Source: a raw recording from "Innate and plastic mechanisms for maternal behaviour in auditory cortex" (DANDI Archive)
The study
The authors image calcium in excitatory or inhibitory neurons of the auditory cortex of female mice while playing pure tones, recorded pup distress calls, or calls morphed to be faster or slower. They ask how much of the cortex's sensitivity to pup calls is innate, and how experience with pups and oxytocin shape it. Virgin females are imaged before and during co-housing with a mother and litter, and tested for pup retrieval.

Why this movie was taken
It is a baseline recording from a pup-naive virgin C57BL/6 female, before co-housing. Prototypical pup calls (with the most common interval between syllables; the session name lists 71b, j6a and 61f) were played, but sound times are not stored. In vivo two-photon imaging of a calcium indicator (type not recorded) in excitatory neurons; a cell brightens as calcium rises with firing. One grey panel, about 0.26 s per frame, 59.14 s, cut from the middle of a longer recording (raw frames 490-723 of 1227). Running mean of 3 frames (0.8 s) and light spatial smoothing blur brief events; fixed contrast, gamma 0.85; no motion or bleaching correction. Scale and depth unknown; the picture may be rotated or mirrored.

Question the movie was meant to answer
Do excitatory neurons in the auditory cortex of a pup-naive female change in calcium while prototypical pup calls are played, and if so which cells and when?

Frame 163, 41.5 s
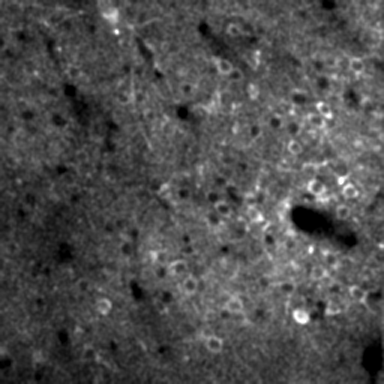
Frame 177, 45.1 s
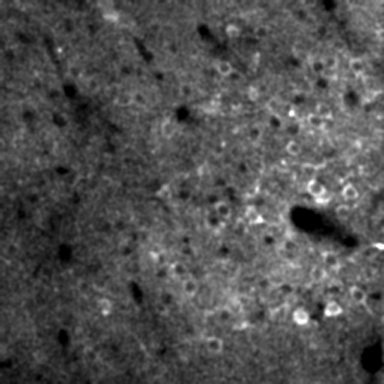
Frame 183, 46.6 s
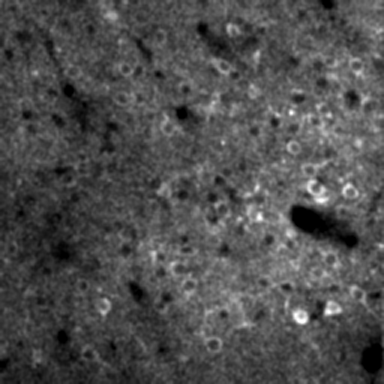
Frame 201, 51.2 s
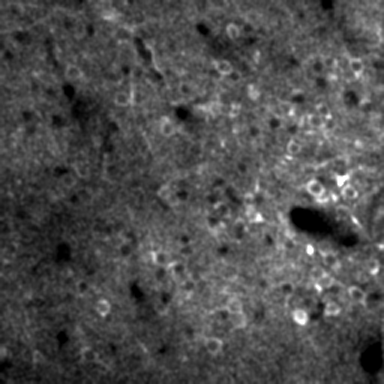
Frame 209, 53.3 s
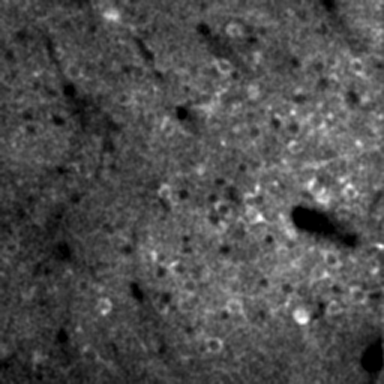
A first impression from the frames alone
Two separated hot spots lie on the long dendrite's course without the whole dendrite lighting. At 48.9 s two compact sites light together. By eye, both fall on the path the long dendrite traced at 40.2 s. At 48.9 s the thick end and the stretches between the sites are not clearly lit, whereas at 40.2 s the dendrite filled along much of its length. The notes recorded only one of these sites and did not link it to the dendrite. If they belong to this dendrite, calcium may have entered locally, through clustered synaptic input or local dendritic spikes, rather than through a spike invading the whole branch. Other processes crossing the plane, or a dendrite dipping in and out of focus, could look the same.

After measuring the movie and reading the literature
Twin dendrite hot spots probably belong to another cell
Two bright dots that seemed to lie on one nerve-cell branch do flash together, but a third dot far from the branch flashes with them in both strong events seen and the dots stay dark whenever the branch itself lights, so they probably belong to something other than that branch.

What cannot be tested comes first: there is no depth stack, no unaveraged raw data and no sound timing, so the owner of these dots cannot be proved. 

The first reader saw two compact dots light together near a long dendrite that stayed dark, and suggested local calcium entry into that branch. The dots are real. A and B are near baseline at frame 191 and reach 11.0 and 7.5 MAD over 192-194. The rest of the branch is flat (-31 +/- 29 units), while the same measure gives 569 +/- 94 when the dendrite fills.

The reading does not hold up well. First, the pair has company. Dot L, 58 px from the dendrite, lights with A and B in 2 of 2 strong events, one in each movie of this field; 0 of 1500 random points did so in both. An edge patch E joins in the main movie but not in the sibling. Second, in 5 of 5 dendrite events A, B and L show no local rise above 1 MAD. Third, the dendrite's ridge passes A and B on opposite sides, at -1.6 and +2.3 px, with intervals excluding zero, and B lies across the dendrite at about 80 degrees in both movies.

Several measurements go the other way. In a weaker third event (134-136) L is only 2.4 MAD, and correlations fall to 0.23-0.34 for A, B and L without the strong event. A's offset is only -0.48 px in one dendrite event. Two of four sites within 2.6 px of the line is about a 0.5% coincidence, although the pair was chosen because it looked aligned. The sibling field was drifting, and its event contains other spots.

The data processing shaped but did not create this. The 3-frame mean turns a single raw frame into a three-frame plateau, and was taken before registration. Smoothing makes a dot 2 px off the shaft look as if it lies on it. One optical plane can join separate structures in appearance. Sideways motion at 192-194 is at most 0.5 px, and image similarity is ordinary.

The most economical account (inference, about 80% that the source is not the dendrite) is one other neuron, or a few co-active processes, meeting the plane at A, B and L. The claim covers two strong events in one field of one animal. A separate pair, P and S1, also co-fires here (r 0.68 and 0.80).

Disconnected regions of one neuron are a recognised feature of such recordings (PMC12121936), as are correlated branches in one plane (PMC6974354); independent dendritic events are rare (PMC6821494). Nothing new in kind remains. The dataset record does not mention dendrites; the source paper could not be opened.

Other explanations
1. Local calcium entry in the traced dendrite (clustered input or local spike). For: near alignment, dark gaps, same raw frame, weak L in the third event. Against: L in 2 of 2 strong events, offsets on opposite sides, no extra local signal at A or B in 5 of 5 dendrite events. About 8%; L would have to share the driving ensemble.
2. Spines on this dendrite, or boutons contacting it. For: A is nearly as small as the smoothing kernel (sigma 1.1-1.3 px) and both sit just off the shaft. Against spines: they should rise when spikes invade the dendrite. Boutons at A, B and L remain possible and are a version of the best explanation. Spines are about 5%.
3. Tissue moving in depth or focus. Against: in 192-194 shifts are at most 0.5 px and similarity to the median is ordinary (16th-62nd percentile); in main the least similar frames have A/B/L at most 1.7 MAD; correlation with shift is -0.12. For: in the sibling the field is drifting (up to about 10 px) and A/B/L correlate 0.48 with shift, but the signal lasts about four frames within a drift of tens of frames. About 4%.
4. Detector or scan artefact (A, L and P share x near 310). Against: B and E are in other columns, B has a tail, and the sites recur at the same tissue position after drift. About 2%.
5. Different cells lit together by a call or population event. Not excluded, since sound times are absent; included in the best explanation.

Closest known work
Nearest: PMC12121936 (opened, passages). It states that single axons and dendritic branches go in and out of the field, so one structure appears as disconnected ROIs far apart, and groups ROIs by correlation. Same situation as A, B and L; differs in being a CA1-axon methods paper. Nothing is left as new in kind; only this instance.
PMC6974354 (opened, passages): apical tuft branches of one L5 neuron in one plane correlate at about r 0.92; branch-specific events under 3%. Same logic; here labelling is dense and ownership untested, and our correlations are lower.
PMC6821494 (opened, passages): contiguous L2/3 and L5 dendrites with depth-motion correction; most dendritic transients are global and independent ones rare. Precedent for the first reader's reading; differs in having contiguous tracing and a somatic reference.
PMC5928246 and PMC9233502 (not opened; search abstracts): subcellular or dendritic imaging in mouse auditory cortex.

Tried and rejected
Local dendritic entry as the main reading: disfavoured by L, opposite-side offsets, and silence in 5 of 5 dendrite events. Depth motion and shared-column artefact: judged unlikely. Peaks common to the two strong events: 4 found (A, B, L and one weak spot at 326,195) against a null mean of 0.5 and maximum 3. Whole-map pixel correlations of the events were only 0.03-0.07, so the repeat is confined to a few sites; the sibling event also contains other bright spots (13 compact peaks in frames 217-224) and the 134-136 event has a strong spot near (198,168) not seen at 192-194. A census of synchronous compact spots gave 63 pairs in main (null mean 27, max 44), 288 in the sibling (null 104, inflated by drift) and 34 in another mouse (null 24, max 43, no excess); not used as proof (a check ran out of memory). Cannot be run: depth stack, unaveraged raw frames, alignment to sound.

